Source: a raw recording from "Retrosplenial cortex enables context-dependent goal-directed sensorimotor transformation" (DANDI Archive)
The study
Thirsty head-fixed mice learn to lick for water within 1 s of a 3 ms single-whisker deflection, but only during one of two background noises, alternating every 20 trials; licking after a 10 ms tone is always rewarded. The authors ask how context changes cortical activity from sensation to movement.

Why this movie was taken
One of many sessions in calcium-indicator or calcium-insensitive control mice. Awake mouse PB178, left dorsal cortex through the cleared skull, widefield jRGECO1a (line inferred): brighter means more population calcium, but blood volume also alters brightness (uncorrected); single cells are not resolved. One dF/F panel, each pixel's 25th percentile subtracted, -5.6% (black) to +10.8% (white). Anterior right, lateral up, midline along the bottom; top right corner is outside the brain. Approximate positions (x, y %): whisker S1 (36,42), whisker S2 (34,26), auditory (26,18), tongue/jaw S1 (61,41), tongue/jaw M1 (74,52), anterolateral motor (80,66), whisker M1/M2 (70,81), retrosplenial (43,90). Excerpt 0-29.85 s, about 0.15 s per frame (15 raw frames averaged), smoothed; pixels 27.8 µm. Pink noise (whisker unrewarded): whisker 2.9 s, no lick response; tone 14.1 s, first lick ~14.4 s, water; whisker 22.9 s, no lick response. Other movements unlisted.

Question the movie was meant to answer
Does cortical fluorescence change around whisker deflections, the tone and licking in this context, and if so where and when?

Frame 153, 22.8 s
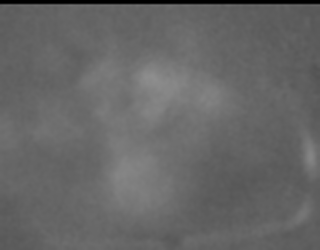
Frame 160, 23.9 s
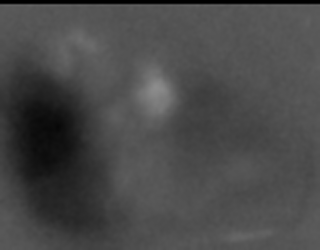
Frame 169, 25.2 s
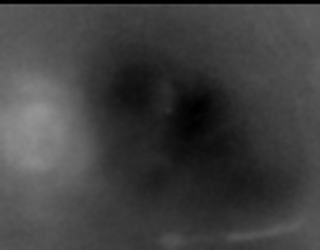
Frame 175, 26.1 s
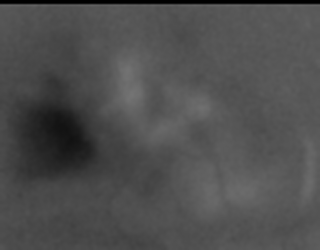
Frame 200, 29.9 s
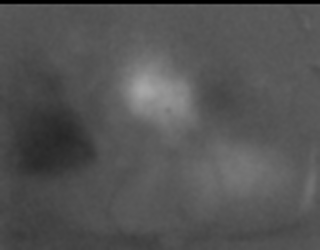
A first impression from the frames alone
A posterior area darkens as a unit and twice shows nearly the same sharp triangular outline. Frames: a large posterior trough at 23.9 s is replaced by a bright patch over a similar region at 25.2 s. A triangular trough appears at 26.1 s and returns in nearly the same outline at 29.9 s; at 26.4 s it has become a crescent near the rim, and at 28.9 s a small dark core is surrounded by brighter tissue. Inference: neurons within one cytoarchitectonic area may pause together and stop at its border, with the pause sometimes contracting or shifting inside it. The 5% fall within one step at 25.5 s is steep for jRGECO1a clearance, so another contribution is possible.

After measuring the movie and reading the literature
Posterior mouse cortex repeatedly dims in similar patches
In awake mice, a patch at the back of the cortex that is probably visual cortex dims for a fraction of a second to a few seconds, and in roughly three in ten of its dark frames the patch has about the same outline; neurons pausing together, a known kind of slow brain fluctuation, is the likeliest but untested cause.

No retinotopic map, spikes, eye video or calcium-insensitive channel exists for this mouse, so the area's identity and the cause of the dimming are untested.

What is seen: late in the clip the posterior cortex of mouse PB178 falls to about -4.4% at 23.9 s, brightens to +2.9% at 25.2 s, falls again from 25.5 s and dims at 29.9 s, the last frame. The two matching outlines are real: masks of frames 175 and 200 overlap with a Jaccard index of 0.72-0.77. The shape also appears in about two further episodes, near 12.5 s and 24.2 s.

But it is a minority shape: 17 of 45 posterior dark frames here, 56 of 196 across five jRGECO1a movies from three mice, exceed 0.5 overlap. Others spread posteromedially or shrink to a rim crescent. Edges are about 0.8 mm wide. Comparing moments at least a second apart, outlines were no more repeatable here (0.40) than at other seeds (0.31-0.52). The steepest step, at 25.5 s, was regional: posteromedial cortex fell as much, while S1 rose.

A neuronal origin is likely. Neighbouring areas moved in opposite directions within 0.15 s, motion stayed below half a pixel, the corner outside the brain did not change, and no visible vessel followed the outline. The single tdTomato clip had no such patch in 200 frames; its changes were broad and vascular, though its steps reached 2.2% and it is a thin control. In the same mouse's other session a rim artefact may have inflated late matches. The source names line GP8.20, with a 150 ms half-decay, so a 4% fall in one frame does not require another source.

That the patch is V1 is inferred from position and from seed-correlation patches in two other movies. Wider visual cortex, reduced visual input, or a recurring wave contour shaped by averaging and scatter remain open.

The source paper studies stimulus responses and pre-stimulus correlations among task areas; keyword searches found nothing on visual dimming. The nearest result is PMC7758730: slow widefield fluctuations in task mice follow V1 spiking and grow with disengagement. Voltage imaging shows V1-wide downswings (PMC12894671), and borders emerge from calcium movies (PMC10174627). What is left as new is small: single dips that sometimes repeat one outline.

Decisive test: overlay troughs on the mouse's retinotopic sign map, with V1 spikes, eye video and isosbestic imaging, over whole sessions.

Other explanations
1. Haemodynamics as main cause: about 10%. For: uncorrected signal, green-yellow excitation absorbed by blood, GFP controls change by about 1% with behaviour, tdTomato steps of up to 2.2% here. Against: sub-0.3 s reversals, opposite-sign neighbours, no vessel pattern, no focal patch in the one tdTomato clip. A slow baseline contribution is likely.
2. Movement, focus or stray light at the posterior rim: about 5%. For: rim darkening occurs in this mouse and may contaminate late other5 troughs. Against: shifts at most 0.4 px, corner flat, patch lies inside the rim and changes shape.
3. Less visual input (eyelid, gaze, light) as the cause of the neuronal drop: about 15%; untested. Against: S1 and frontal troughs occur in the same seconds (frames 88-94, 168-171).
4. Wider visual patch including higher areas, not V1: about 25%; untestable without a sign map.
5. A wave or gradient whose half-depth contour happens to recur, shaped by scatter, averaging and percentile subtraction rather than by an area border: about 20%. For: non-special Jaccard, 0.8 mm edges. Against: similar outline in other sessions and mice.
Rivals 3-5 overlap with a neuronal origin, so the numbers do not sum to 100%.

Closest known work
NEAREST: PMC7758730 (opened): widefield calcium in awake task mice; V1 fluorescence predicts local spiking (Neuropixels), muscimol removes about 81% of 3-6 Hz power, fluctuations grow with disengagement. Same: slow V1 calcium fluctuations reflect local spiking. Differs: GCaMP, power not single troughs, fluctuations predominantly global, outline not examined in the passages read. Left as new: only that single unaveraged troughs sometimes repeat one outline in the visual region.
PMC12894671 (opened): spontaneous and evoked 5-Hz bouts in V1 by voltage imaging, with hyperpolarization of the entire V1 pyramidal population in evoked bouts. Differs: voltage, rhythmic, atlas ROI.
PMC10174627 (opened): areal domains and borders recovered by ICA from transcranial calcium movies, compared by Jaccard. Differs: statistical components of 20 min, not single dark frames.
PMC10015011 (opened): more local wave patterns in awake cortex; no V1 outline.
PMC5883328 (opened): arousal depolarizes then hyperpolarizes V1, over seconds.
PMC5550430 (opened): induced V1 seizures as standing waves; different phenomenon.
PMC6181368 (opened): Thy1-jRGECO1a kinetics. PMC12119086 (opened): haemodynamic caveat.
PMC4686423 (abstract opening only): thalamic reticular activation induces slow waves in a restricted cortical region; possible mechanism.

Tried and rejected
Vessel outline, motion and lamp flicker, and 'too fast for jRGECO1a' (GP8.20) did not explain it. The test of whether this patch's outline is more stereotyped than other seeds came out against that idea. Edge widths in other5 (0.34-0.68 mm) are not trusted: its core is clipped at black. Registration between sessions returned exactly zero and was not relied on; common alignment was judged by eye. Literature: 10 searches used.
Could processing make it? Averaging 15 raw frames (0.15 s) can blend a moving front into a static patch and hides faster onsets; the 25th-percentile subtraction sets zero but yields various shapes (160, 177, 197), so it does not impose one outline. Smoothing and skull scatter blur edges. One 30 s excerpt per session gives no rate.

